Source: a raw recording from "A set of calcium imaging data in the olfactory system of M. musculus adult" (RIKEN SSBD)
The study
The authors use in vivo two-photon GCaMP imaging of sensory neurons, their axon terminals in olfactory bulb glomeruli, and mitral/tufted cells. They compare activity during nasal airflow (natural breathing, artificial sniffing or continuous flow) and during odors at several dilutions.

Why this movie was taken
It is one trial of a series pairing benzaldehyde or valeraldehyde with continuous or periodic airflow. Here file labels suggest valeraldehyde 1:100 with continuous nasal airflow in place of sniff pulses; the odor itself may be pulsed. The signal is thought to come from mitral/tufted cell dendrites in glomeruli (inferred). The GCaMP variant is not recorded. Both panels show the same 509 x 24 µm strip, 0.66 µm per displayed pixel. Top: gray fluorescence, fixed contrast, lightly smoothed. Bottom: dF/F against the mean of 47-52 s, blurred by 4 µm: black no change, red +30%, yellow +80%, white +150% or more, blue -25%, cyan -50%. There are 207 frames 0.106 s apart, each the mean of 3 scans, covering 47.0-68.8 s of a 76 s recording. Odor onset near 54 s is inferred from other trials, not recorded; the offset is unknown. Motion and bleaching are not corrected, and detector offset is not subtracted.

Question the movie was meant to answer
Does calcium signal change along the strip around odor delivery under continuous airflow, and if so where, when and in which direction?

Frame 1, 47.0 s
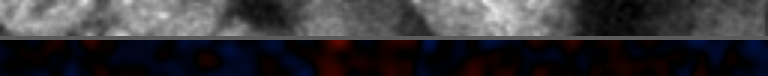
The strip crosses a row of olfactory bulb glomeruli, the neuropil balls where axons of sensory neurons sharing one odorant receptor meet the apical dendrites of mitral and tufted cells. About five fluorescent territories, probably each a glomerulus or part of one, are separated by darker gaps that likely hold unlabelled periglomerular cells, glia or vessels. If GCaMP sits in mitral/tufted dendrites, as inferred, its fluorescence follows calcium entering through voltage-gated channels and NMDA receptors as sensory axons release glutamate. Periglomerular and short-axon cells can oppose this drive, so from other work an odor may raise calcium in some glomeruli and lower it in others. Sensory neurons also respond to airflow itself, and sniffing normally packages input into bursts. Continuous flow removes that rhythm, so the trial asks what valeraldehyde evokes without it.

The dendrites are now at their pre-odor level under airflow. The dF/F map has only weak, scattered patches of both signs that do not fill any glomerulus, as expected from noise and small ongoing fluctuations. Resting brightness differs between glomeruli, but this may reflect indicator expression, dendrite density or depth as much as calcium. Baseline calcium need not be minimal, so there may be room for decreases as well as increases.

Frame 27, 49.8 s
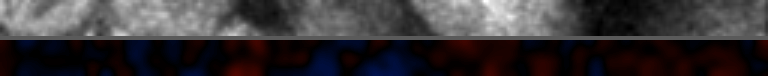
The mitral/tufted dendrites hold their pre-odor calcium level under airflow: no glomerulus departs steadily from baseline in these 2.8 s. A weak rise spreads over the two glomeruli at one end and the brightest one near 48.4 s, while the dim glomerulus between them stays flat or slightly low. By 48.8 s the dim one is weakly up and the end pair weakly down, and at 49.8 s it has dipped again. These shifts stay well under 30% and reverse within about half a second, so they do not count as responses. They could be small spontaneous synaptic drive differing between glomeruli, but noise or slight tissue movement explains them as well, particularly at glomerular edges.

The lack of a trend suggests that any response to the airflow itself has settled, probably because receptor adaptation and local inhibition balance a constant input. Steady calcium does not mean silent cells, since tonic firing can leave fluorescence constant.

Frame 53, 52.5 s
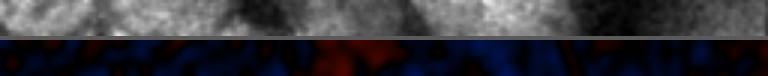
The mitral/tufted dendrites still hold their pre-odor level, but some of the fluctuation now spans whole glomeruli. The brightest glomerulus is weakly up at 50.2 s, down across most of its width at 51.1 s, slightly up again by 51.6 to 52.1 s and down at 52.5 s. Its dim neighbour rises weakly only at 52.5 s, as the brightest one dips, so the two do not move together.

Such glomerulus-wide shifts would fit synaptic input shared by sister dendrites. In other work, these cells are linked by gap junctions and glutamate spillover, and external tufted cells can burst spontaneously. Slight focus movement could do the same, and a few reversals do not establish a rhythm or inhibition between neighbours. The brief spot at the second glomerulus's edge at 52.1 s is gone by 52.5 s, so probably reflects tissue movement or a small process. No odor-like response has begun.

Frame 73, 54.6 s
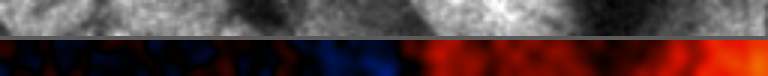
The odor response has begun, close to the inferred onset, and two glomeruli are driven in sequence. The far-end glomerulus moves first: its dendritic calcium is already about +15% at 54.5 s and +35% at 54.6 s. The brightest one is still at baseline at 54.5 s and reaches about +15% across its width at 54.6 s, one frame later. Both showed only weak fluctuations through 54.4 s. Tissue movement is unlikely to brighten so much of both territories while their outlines stay nearly in place. The dark gap between them lifts too, so out-of-focus dendrites may add light there.

Sensory neurons whose receptors bind valeraldehyde are probably releasing glutamate onto these dendrites, depolarizing them and opening calcium channels. A lead of about 0.1 s would fit higher receptor affinity or faster odor arrival for the far-end glomerulus. Its true fractional rise is probably larger still, because uncorrected detector offset dilutes dim tissue most.

The pair at the other end stays near baseline, so the drive is selective, as expected if each glomerulus serves one receptor. The dim glomerulus beside the brightest dips by about 4%; this could be early inhibition, but it remains at the edge of its pre-odor range.

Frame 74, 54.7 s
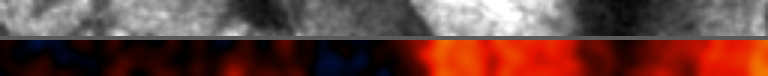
The brightest glomerulus is still being driven harder: within a single 0.1 s step its dendritic calcium climbs from about +15% to +35%, reaching above +40% on the side facing the dim glomerulus. Fine internal features keep their positions while the tissue around them brightens, so this is calcium entry rather than movement. A narrow zone inside rises less, to about +30%, perhaps because it holds fewer responding dendrites.

The far-end glomerulus, which led the response, has stopped climbing at about +33 to 35%, so the two peak one frame apart under the same steady flow. Differences in receptor affinity, sensory input or local inhibition could each cause this.

The dim glomerulus's dip shrinks toward baseline just as its neighbour rises, which weakens the earlier suggestion of fast inhibition. The pair at the other end shows only weak, patchy changes within their pre-odor range, so the response remains selective.

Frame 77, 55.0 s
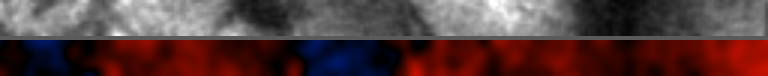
The first calcium response is brief: the brightest glomerulus holds its peak of about +35% through 54.8 s, then drops to roughly +25% at 54.9 s and only +11% at 55.0 s. The far-end glomerulus falls less steeply, to about +18%. Outlines stay in place and the first glomerulus does not dim in parallel, so the dendrites are probably clearing calcium after its entry is sharply cut.

Steady airflow alone therefore does not sustain the response. Periglomerular inhibition of the dendrites, or GABA and dopamine suppressing sensory terminals, could end it this quickly; so could a pulsed odor supply.

The second glomerulus now responds as well: its calcium rises to about +8% at 54.9 s and +12% at 55.0 s across its width, against a pre-odor range of only about 4% either way. It starts about 0.4 s after the far-end one, so its receptor input is probably weaker or later. The dim glomerulus stays weakly below baseline in every frame, reaching about -4% at 55.0 s, which is still at the edge of its pre-odor range.

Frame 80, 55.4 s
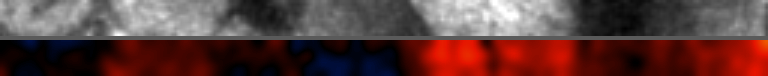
The brightest glomerulus is driven a second time. Its dendritic calcium falls almost to baseline by 55.1 s, recovers only to about +9% at 55.3 s, then jumps across nearly its whole width to about +23% at 55.4 s, again with the narrow internal zone rising less. The edges stay in place and the first glomerulus does not brighten, so movement is unlikely.

The earlier drop was therefore not lasting adaptation: sensory terminals can still release glutamate, or tufted cells burst again as inhibition fades. This peak comes about 0.6 s after the first and is about a third smaller. A pulsed odor, residual breathing or circuit bursting could each set that gap, but two events do not prove a rhythm.

The far-end glomerulus dips only to about +14% and recovers to +19%, so its calcium never returns to baseline between the two peaks and its input or clearance probably differs. The second glomerulus has held about +9 to 13% since 55.0 s, a weak but steady response. The dim glomerulus's dip shallows slightly as its neighbour rises, which argues against fast lateral inhibition from it.

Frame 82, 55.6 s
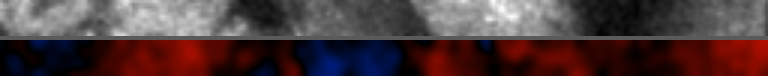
The second burst in the brightest glomerulus is as short as the first: its dendritic calcium slips to about +19% at 55.5 s and to roughly +8%, patchily, at 55.6 s. Drive is being cut off again, by a pulse in odor supply, local inhibition or the end of a tufted-cell burst. The far-end glomerulus peaks at about +21% at 55.5 s and sags less, to about +14%, so its calcium stays more sustained.

The second glomerulus instead holds at about +13 to 14% across its width. A slow rise since 55.0 s, kept up while the brightest one falls, fits weaker or later receptor input and makes a strip-wide focus shift unlikely.

The dim glomerulus's dip deepens to around -6% over most of its width, now just beyond its pre-odor range, as its neighbour falls. Fast inhibition would deepen it during the rise, so inhibition delayed by a few tenths of a second fits better, though withdrawn excitation or local movement could also explain it.

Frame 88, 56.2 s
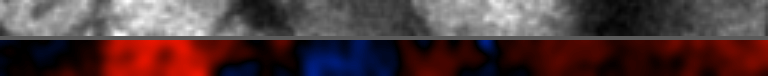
The brightest glomerulus receives a third, weaker burst: its dendritic calcium bottoms near baseline at 55.7 s, builds to about +17% at 56.0 s and is nearly gone by 56.2 s. The three peaks, about +35, +23 and +17%, lie roughly 0.6 s apart, so its drive is probably periodic but fading, through receptor adaptation or growing presynaptic inhibition. The far-end glomerulus sags and recovers in step, which suggests a shared source. Pulsed odor fits best: companion continuous-flow trials with either odor show the same spacing once odor arrives and none before it, and 0.6 s is the artificial sniff interval of the periodic trials. Movement with breathing is unlikely because the first glomerulus stays flat.

The second glomerulus keeps gaining, now about +23% across its width, confirming a slow response. It swells at 55.7 s and again at 56.1 to 56.2 s, each time as the brightest falls, perhaps because weaker receptor input reaches threshold later in each cycle.

The dim glomerulus stays around -5 to -7% throughout, even during its neighbour's burst. This corrects the idea that its dip follows each burst; sustained inhibition or withdrawn tonic drive fits better.

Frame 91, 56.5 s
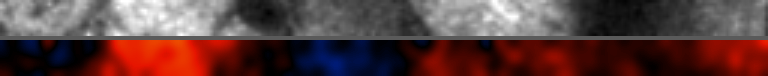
The second glomerulus now carries the strongest response on the strip: its dendritic calcium climbs in small steps from about +23% at 56.2 s to roughly +31% at 56.5 s, filling its width inside steady edges. Calcium is probably entering faster than it is cleared, through summed weak receptor input or slow NMDA-receptor and metabotropic glutamate currents. It keeps rising while the brightest glomerulus recovers, which weakens the earlier suggestion that the two alternate.

The brightest glomerulus reaches its trough at 56.3 s, about 3% below baseline, then regains about +10%, patchily, by 56.5 s. A fourth, weak burst is starting near the time the 0.6 s spacing predicts. The far-end glomerulus dips to about +6% at 56.3 s and climbs to about +16% with it, strengthening the case for a shared periodic drive. The first glomerulus shows no such cycle, so breathing-linked movement is an unlikely source.

The dim glomerulus remains suppressed, near -5%, but more patchily by 56.5 s. The first glomerulus stays near baseline, so the response is still selective.

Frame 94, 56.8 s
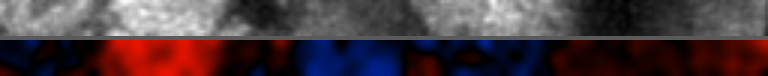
The brightest glomerulus completes a fourth, weaker burst: its dendritic calcium peaks at about +13% at 56.6 s, then falls within 0.2 s to slightly below baseline over most of its width. The peak comes about 0.6 s after the third, as predicted, which strengthens the case for periodic drive that is fading. Adaptation of the sensory neurons or growing presynaptic inhibition could shrink each burst, and the slight undershoot would fit inhibition briefly outlasting the excitation.

The second glomerulus stops climbing and eases to about +23%, still across its full width, so calcium clearance now slightly outpaces entry. The far-end glomerulus also sags, to roughly +8%.

The dim glomerulus's suppression becomes more uniform and slightly deeper, about -8%, and holds through its neighbour's burst, supporting sustained inhibition or lost tonic drive. Several glomeruli dim together here, but the first one does not change, which makes a strip-wide focus shift an unlikely cause.

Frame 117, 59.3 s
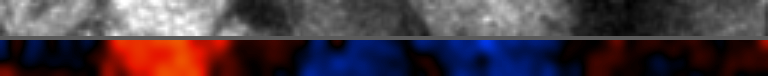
The periodic drive persists while slow excitation and suppression build around it. The glomerulus that was brightest before odor rises near 57.2, 57.8, 58.4 and 59.0 s, so the 0.6 s rhythm runs without a missed cycle. Its peaks shrink from about +7 or 8% to +3% and its troughs deepen from about -5 to -9%. Its average calcium therefore slides from slightly above baseline to slightly below it, as adaptation or presynaptic inhibition spends the excitation and some net suppression emerges. The low value at 59.3 s is the trough of one cycle.

The far-end glomerulus pulses in step, between about +5% and +12%, so its response weakens but has not ended. The first glomerulus shows almost no such pulse, which favours shared pulsed input over breathing-linked movement.

The second glomerulus levels near +21 to 31% until 58.0 s, then climbs to about +33% by 59.3 s. Its dendrites are probably gaining calcium again from sustained, summating receptor input or slow glutamate currents, so the earlier levelling was a pause. The dim glomerulus stays suppressed near -7%, apart from a brief shallowing at 57.6 to 57.7 s.

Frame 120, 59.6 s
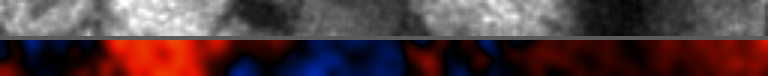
The formerly brightest glomerulus receives another weak pulse: over 0.3 s its dendrites climb from about -9% across most of their width to about +2%, with patches slightly higher, at 59.6 s. The peak falls where the unbroken 0.6 s series places it, so the periodic drive is intact but now barely lifts calcium to its pre-odor level. Inhibition or reduced tonic input beneath the pulses probably holds it down.

The far-end glomerulus rises with it, from about +3% to +13%, again suggesting a shared source. Its pulse has scarcely shrunk over the last few cycles, so its sensory input probably adapts less than that of the formerly brightest one.

The second glomerulus stays strongly excited and eases slightly, from about +33% to +29%, as the other two peak. A small dip at that phase fits later receptor input or brief inhibition in each cycle, although one dip alone is weak evidence. The dim glomerulus shallows slightly, from about -9 to -7%, as its neighbour recovers, consistent with sustained inhibition or lost tonic drive.

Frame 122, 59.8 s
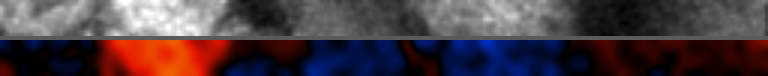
The formerly brightest glomerulus sinks again as its weak pulse ends: its dendritic calcium goes from about +2% at 59.6 s to -7% across most of its width by 59.8 s. The decline begins as patches at 59.7 s, then fills the territory while its edges stay in place. This is the falling half of the same 0.6 s cycle.

Peak and trough now lie around a mean of about -4%, whereas the first full cycles averaged near +10%. Net suppression is therefore emerging beneath pulses that continue. Periglomerular inhibition or reduced tonic sensory input could lower that average. Bleaching is an unlikely cause, since the first glomerulus keeps its brightness.

The far-end glomerulus falls in step, from about +13% to +4%, again pointing to shared pulsed input. The second glomerulus instead gains, to about +34%, so its sustained drive continues with a small modulation opposite to the others. The dim glomerulus remains suppressed near -7%.

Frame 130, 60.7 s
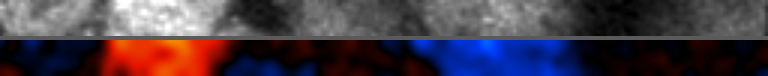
The formerly brightest glomerulus completes one more weak pulse, then falls into its deepest suppression so far. Its dendritic calcium troughs near -11% at 59.9 s, recovers to about +1% at 60.2 s, the tenth peak in the 0.6 s series, then sinks without pause to roughly -17% across its whole width by 60.7 s. The fall starts as an ordinary downstroke but passes every earlier trough, so excitation is no longer offsetting the suppression beneath it. Growing periglomerular inhibition or reduced tonic sensory release could cause this.

The far-end glomerulus rises to about +12% in step, then returns to baseline for the first time since the response began. The second glomerulus dips to about +28% at the others' peak and then reaches its highest value, about +39%, at 60.5 to 60.6 s before easing to +35%. Its small modulation thus runs opposite to theirs, from later input or inhibition within each cycle.

The dim glomerulus stays near -6% until 60.6 s, then turns slightly positive at 60.7 s while the second glomerulus is still strongly excited. If its suppression has lifted, that excitation is not what held it down.

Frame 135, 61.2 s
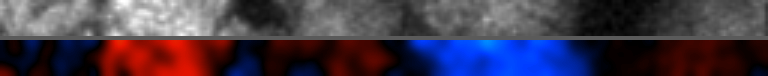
The mitral/tufted network changes state, most likely because the odor supply has ended. The 0.6 s series predicted a peak near 60.8 s in the formerly brightest and far-end glomeruli, and neither delivers one. In companion continuous-flow trials the pulses also stop at this time, whichever odor was given.

The formerly brightest glomerulus sinks steadily to about -24% across most of its width. A fall this deep suggests that tonic firing present before odor has been silenced. In other mice, resting glomerular activity depends on spontaneous and airflow-driven sensory firing (PMC13116878), and suppressed mitral/tufted calcium usually comes with reduced glutamate input (PMC8059884). Sensory release depressed after strong activation is therefore a good candidate, with lingering periglomerular inhibition as an alternative.

In the second glomerulus, calcium holds near +35% until 60.9 s, then declines to about +21% by 61.2 s, so clearance now outpaces entry. The dim glomerulus stays weakly positive, about +3 to 6%. Its suppression lifted before the second glomerulus faded, so it tracks the odor rather than that neighbour. The far-end glomerulus stays within a few percent of baseline. These opposite signs argue against bleaching or a uniform focus shift.

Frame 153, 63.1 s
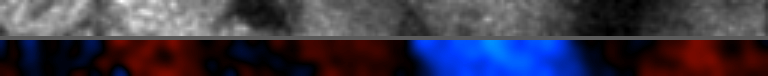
The mitral/tufted network stays in its late state: the second glomerulus's excitation drains slowly while its formerly brightest neighbour beyond the dim glomerulus remains suppressed. The second glomerulus's dendritic calcium holds near +20% until 61.5 s, then falls gradually to about +7%, patchily, by 63.1 s. Earlier bursts elsewhere on the strip collapsed within 0.3 s, so indicator and clearance kinetics alone probably do not set this slow decline. Residual glutamate drive or slow receptor currents may be fading instead, fitting odor withdrawal.

The formerly brightest glomerulus levels off near -27%, with no visible recovery and no 0.6 s pulses for almost 2 s. Its calcium has probably reached a floor for continuous flow, with the tonic firing and spontaneous drive behind it reduced by lasting inhibition or lost sensory release.

The dim glomerulus stays weakly positive, at about +5 to 10%, so its suppression has indeed lifted. The far-end glomerulus rises to about +12% at 61.4 s, subsides to +3%, and is near +8% at 63.1 s while its suppressed neighbour stays flat, which points to separate, irregular input, though local movement could contribute.

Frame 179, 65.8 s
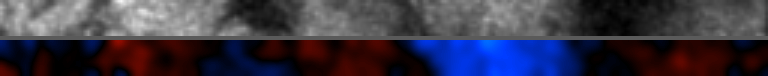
The formerly brightest glomerulus is beginning to regain its resting drive, but very slowly. Its dendritic calcium eases from about -27% at 63.1 s to roughly -20% by 65.8 s. The lift is gradual and slightly larger on the side facing the far-end glomerulus, while a small central patch stays lowest. Its edges stay largely in place, and the first glomerulus barely changes, so bleaching cannot explain it, though slow local focus drift could produce part of so small a change.

This suppression is too slow for fast GABA-A inhibition from a single burst. Continued periglomerular firing, GABA-B or dopamine action on sensory terminals, or receptor adaptation that recovers slowly would fit better. The 0.6 s rhythm does not return in any glomerulus, as expected if odor pulses had driven it.

The second glomerulus drains only slightly more, from about +10% toward +6%, with a swell to about +10% at 64.5 to 64.7 s, so a small residual drive or a shifted baseline remains. The dim glomerulus stays near +6%, the far-end one eases from about +8 to 4%, and the first stays about 1% below baseline.

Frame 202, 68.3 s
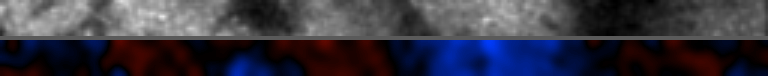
The formerly brightest glomerulus keeps recovering slowly: its dendritic calcium eases from about -20% at 65.8 s to roughly -14% by 68.3 s, while the small central patch stays lowest. The lift is small, but it continues the earlier trend with edges in place, so tonic firing or spontaneous drive is probably returning as lasting inhibition or receptor adaptation wears off. Slow focus drift remains possible. The suppression has now lasted more than 7 s, far longer than the 0.6 s bursts that preceded it.

The second glomerulus swells to about +10% at 66.3 s, turns patchy at about +1 to 4% from 66.7 to 67.4 s, then is only weakly positive. Its excitation is essentially over, which weakens my earlier suggestion of a residual drive or shifted baseline; the brief swell is probably spontaneous input or movement. The dim glomerulus stays near +5%, without a trend, and the first and far-end glomeruli stay within a few percent of baseline, so suppression is the main odor aftereffect still visible.

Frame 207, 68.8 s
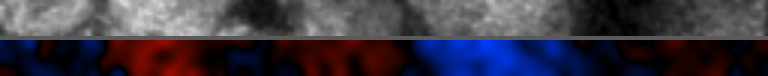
The mitral/tufted network ends the movie still in its aftereffect state: the formerly brightest glomerulus holds near -14 to -15% across its width, with the central patch lowest and no further recovery over 0.5 s. Its tonic drive is therefore still reduced more than 8 s after the pulses stopped. The first glomerulus has lost only about 2%, so bleaching can account for little of the deficit, and a companion trial with the same odor and flow ends about as low.

The second glomerulus is weak and patchy until 68.6 s, then swells to about +10% across most of its width by 68.8 s. Its edges stay in place, so this is probably spontaneous synaptic input like the swell at 66.3 s, but a one- or two-frame rise could also be noise or movement. The dim glomerulus stays near +6%, and the first and far-end glomeruli only flicker.

Under continuous airflow, then, this strip shows odor-locked pulses shared by two glomeruli, one slow excitation, one suppression lasting only as long as the pulses and one lasting far beyond them.

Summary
In each glomerulus, sensory axons sharing one receptor excite mitral/tufted dendrites, the inferred GCaMP source, while periglomerular cells inhibit the dendrites and the axon terminals. From 47.0 to 54.4 s, dendritic calcium only fluctuated by about 5%. It then rose in the far-end glomerulus (54.5 s) and, one frame later, in the brightest, both peaking near +35%. Ten pulses followed in step in both, about 0.6 s apart, until 60.2 s. In the brightest they shrank from +35% to about baseline as the mean beneath them fell; in the far-end one they settled near +12%.

The second glomerulus rose slowly from 54.9 s, peaked near +39% at 60.5 to 60.6 s and drained after 60.9 s. The dim glomerulus stayed near -5 to -9% until 60.6 s, then turned weakly positive. The brightest sank to about -27% by 61.7 s and recovered only to -15% by 68.8 s. These sizes are underestimates, because detector offset is included.

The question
Yes: calcium changes along the strip, differing in sign and timing between glomeruli. The far-end and brightest rise first (54.5 to 54.7 s), the second rises slowly (54.9 to 60.6 s), the dim one falls, and the brightest reverses to long suppression (60.4 to 68.8 s). The first shows no clear response. Its steadiness and the opposite signs within one frame exclude uniform bleaching or focus drift. A second trial with the same odor and flow repeats every one of these courses.

Companion trials show what continuous flow changes. Periodic flow drives a 0.6 s rhythm before, during and after odor in all five glomeruli; under continuous flow it appears only between about 54.5 and 60.4 s. The answer is clear for where, when and in which direction. Odor timing is still inferred, there are two trials per condition, and local movement is uncorrected.

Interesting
1. The pulses most likely reflect odor delivered in 0.6 s pulses within steady air. They start and stop together in all four continuous-flow trials, with either odor. The first and dim glomeruli, nearly pulseless here, pulse strongly to benzaldehyde, which argues against movement. I am confident of the rhythm and fairly confident of its source. Record odor concentration at the nose and give an unpulsed odor.

2. The brightest glomerulus is suppressed for over 8 s after the pulses end. Suppressed mitral/tufted calcium usually accompanies reduced glutamate input (PMC8059884), so receptor adaptation or GABA-B or dopamine action on terminals could explain it. Yet in the periodic trials this glomerulus still follows each airflow pulse while suppressed, about as strongly as before odor, so its sensory input is not simply lost. I am confident of the suppression, less of its site. Image glutamate and dendritic calcium together and block GABA-B and D2 receptors.

3. The dim glomerulus's suppression tracks the odor, not the second glomerulus, which is still near +35% when it lifts. In the periodic trials its airflow rhythm also shrinks about fourfold during odor and returns afterward. Valeraldehyde acting on its receptor, or inhibition driven by pulsing neighbours, could do this; confidence is moderate for the tracking, low for the cause. Image its sensory terminals, then silence short-axon cells.

